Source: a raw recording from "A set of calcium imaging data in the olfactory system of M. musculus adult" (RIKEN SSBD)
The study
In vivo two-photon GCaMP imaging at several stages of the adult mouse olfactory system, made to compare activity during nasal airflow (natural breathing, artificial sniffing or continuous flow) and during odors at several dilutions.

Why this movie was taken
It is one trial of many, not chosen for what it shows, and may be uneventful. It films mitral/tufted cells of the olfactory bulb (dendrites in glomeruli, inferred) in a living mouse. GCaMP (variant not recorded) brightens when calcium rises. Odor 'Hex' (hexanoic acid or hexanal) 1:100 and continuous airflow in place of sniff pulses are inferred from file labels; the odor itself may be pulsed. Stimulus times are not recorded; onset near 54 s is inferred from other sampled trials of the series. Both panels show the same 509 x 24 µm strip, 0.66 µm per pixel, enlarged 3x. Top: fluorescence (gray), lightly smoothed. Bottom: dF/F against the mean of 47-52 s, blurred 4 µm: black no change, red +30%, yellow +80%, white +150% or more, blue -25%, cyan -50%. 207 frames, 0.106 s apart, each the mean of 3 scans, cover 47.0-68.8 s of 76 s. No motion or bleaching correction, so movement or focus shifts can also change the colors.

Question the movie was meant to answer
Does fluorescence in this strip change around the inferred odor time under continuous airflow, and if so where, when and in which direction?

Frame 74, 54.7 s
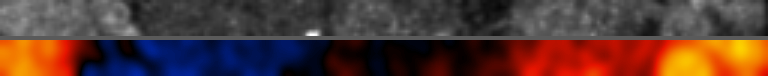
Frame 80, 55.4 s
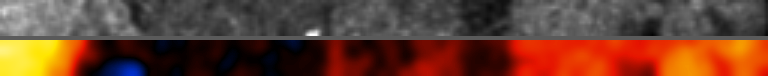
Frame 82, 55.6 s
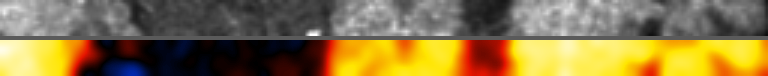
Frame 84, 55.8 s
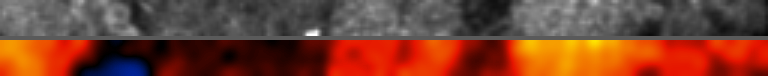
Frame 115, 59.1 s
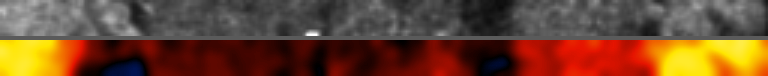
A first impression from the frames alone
One slow glomerulus-like stretch facilitates, outlasts the volleys and stays excited while its fast neighbours are suppressed. Seen: this stretch barely changes in the first volleys (near its mean at 55.0-55.7 s), then its pulses grow from about 8% to 25%, each about 0.25 s behind the ends. It peaks at about 28% at 60.8-61.2 s and returns to its mean by 62.6 s. At 61.3 s it is strongly positive while every fast stretch is about 15-18% below baseline, with a sharp border between them. Known: glutamate input to mitral/tufted dendrites can build up over successive inhalations (PMC8059884). Inference: facilitating or low-affinity sensory input, loss of feedforward inhibition, or slow dendritic depolarisation could all produce it. The opposite sign just after the stimulus, with a sharp border, is the less expected part.

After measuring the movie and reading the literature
One slow odor patch stays active after offset
In one strip of mouse olfactory bulb, a patch about 100 µm wide brightens slowly during a 6-second odor and stays bright for about two seconds after the odor ends, while the patches on both sides drop below their resting level; this happened in all four trials examined, all from the same field with the same odor.

Each glomerulus of the olfactory bulb pools the input of one receptor type, so neighbours can respond to the same odor with different time courses. The first reader noticed one such difference, and most of it holds in 4 of 4 trials, all of one field and one odor. What causes it could not be tested: there is no sensory-input imaging, other dilution or no-odor trial.

During the odor most of the strip brightens at once, in volleys about 0.60 s apart. A stretch from 99 to 199 µm hardly changes at first in this movie. Its mean climbs to about 20%, peaks at 28% at 60.9 s and returns to baseline near 62.7 s. Shortly after offset it is 15-43% above baseline in the four trials while both ends are 15-31% below. Movement, saturation, repeated frames and linear light leak do not explain this. Frames average three scans and the color panel is blurred by 4 µm, which can soften borders and pulses but cannot create opposite signs 100 µm apart; the excerpt begins 7 s before odor, so slow drift over the whole recording is unchecked.

Three parts need changing. The pulses do not significantly facilitate in any of four trials; a plateau grows beneath them. The stretch is not alone: the oblique structure also stays up in four of four, and a small spot escapes suppression. And the slow stretch itself ends 7-16% below baseline, so part of the contrast is the same excitation-then-undershoot sequence running later.

The best explanation is a glomerulus with slow excitation beside fast, adapting ones, which is ordinary in kind: glutamate imaging found slow facilitating rises, with hexanoic acid as an example, and prolonged increases after offset, and such diversity largely survives postsynaptic block. Release from lateral inhibition fits the weak early response in continuous flow, but in both periodic trials the stretch rises from the first odor cycle. Residual odor is not excluded.

The least expected result is in the two periodic-flow trials. The slow stretch's pulses, nearly in step with its neighbours in clean air, drift 0.12-0.14 s later during odor and stay late for about 2.8 s of clean-air sniffs in one trial and about 4 s in the other, while the middle stretch keeps its timing within 0.012 s. A constant-timing simulation does not reproduce this up to 63.6 s. The oblique structure drifts less, in the same direction.

The probable source, Iwata and colleagues 2017 on phase coding (seen only as a reference), could not be read and may plot these trials. The decisive tests are sensory-axon imaging of the same stretch, lower dilutions and no-odor trials.

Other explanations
None of rivals 1-3 can be decided with these movies.
1. Inhibition from strongly driven neighbours, lifted as they adapt and stop. For: little early response in trials 37, 38 (cycles 3-4 of trial 38 at -0.04, -0.01), near-antiphase ripple, after-response when neighbours fall silent. Against: in trials 39 and 40 the stretch rises from the first odor cycle (+0.12, +0.16), when neighbours are most active, and keeps rising after they level off. Likelihood 0.2.
2. Slow clearance of odor from the nose (a special form of the input explanation). For: after-response and late pulses both persist for seconds of clean air; an acid could be sticky. Against: fast stretches stop within about 0.5 s, so only a receptor sensitive to residue would show it, and that one should have responded early. Likelihood 0.2.
3. Slow dendritic depolarisation or calcium build-up. A leaky sum of the left end's drive (tau 2.6-3.8 s) explains R2 0.48-0.62: partial. Likelihood 0.1.
4. Out-of-focus light, motion, bleaching, display. Against: opposite signs with a sharp border, 4 of 4 trials, poor mixture fit, stable spot. A nonlinear or unsampled out-of-plane source is not excluded. Likelihood 0.03.

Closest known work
NEAREST: PMC8059884 (opened): glutamate on mitral/tufted dendrites shows facilitating, adapting, suppressive and prolonged post-offset responses differing between glomeruli for one odor, with matching calcium; hexanoic acid is a facilitating example. Same: slow rise, slow return. Left over here: opposite sign of adjacent stretches after offset, and pulse timing that drifts during odor and stays late after it; neither was found in the passages read.
PMC8578712 (opened in passages): slow diversity persists after postsynaptic block, favouring sensory input; blocking reduced adaptation.
PMC6597857 (opened in passages): mitral responses that outlast any sensory input, source unknown.
PMC11908152 (opened in passages): excited and suppressed mitral/tufted glomeruli coexist.
PMC3610170 (opened in passages): offset responses in awake mice can come from sniff bursts; in trials 39 and 40 one fixed clock fits before and after odor.
PMC3761593 (Patterson 2013, odor afterimage): not in the open collection; by title the closest for persistence.
PMC7378796 (opened in passages): cites Iwata 2017.

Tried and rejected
Pulse facilitation: 0 of 4 trials significant. Light leak: mixture R2 0.17-0.50. Drift or focus: spot moves about 1 px. Repeated frames or saturation: none of note. Leaky sum of the fast drive: partial fit. Fitting bias as the cause of the timing drift: null simulation, rejected up to 63.6 s. Cross-correlation lags in continuous flow ambiguous between -0.35 and +0.29 s. Pre-odor lags in continuous flow meaningless, ripple about 0.01. Linearised gray exaggerates dF/F relative to the color panel, so decoded color was used for sizes; for timing both agree.

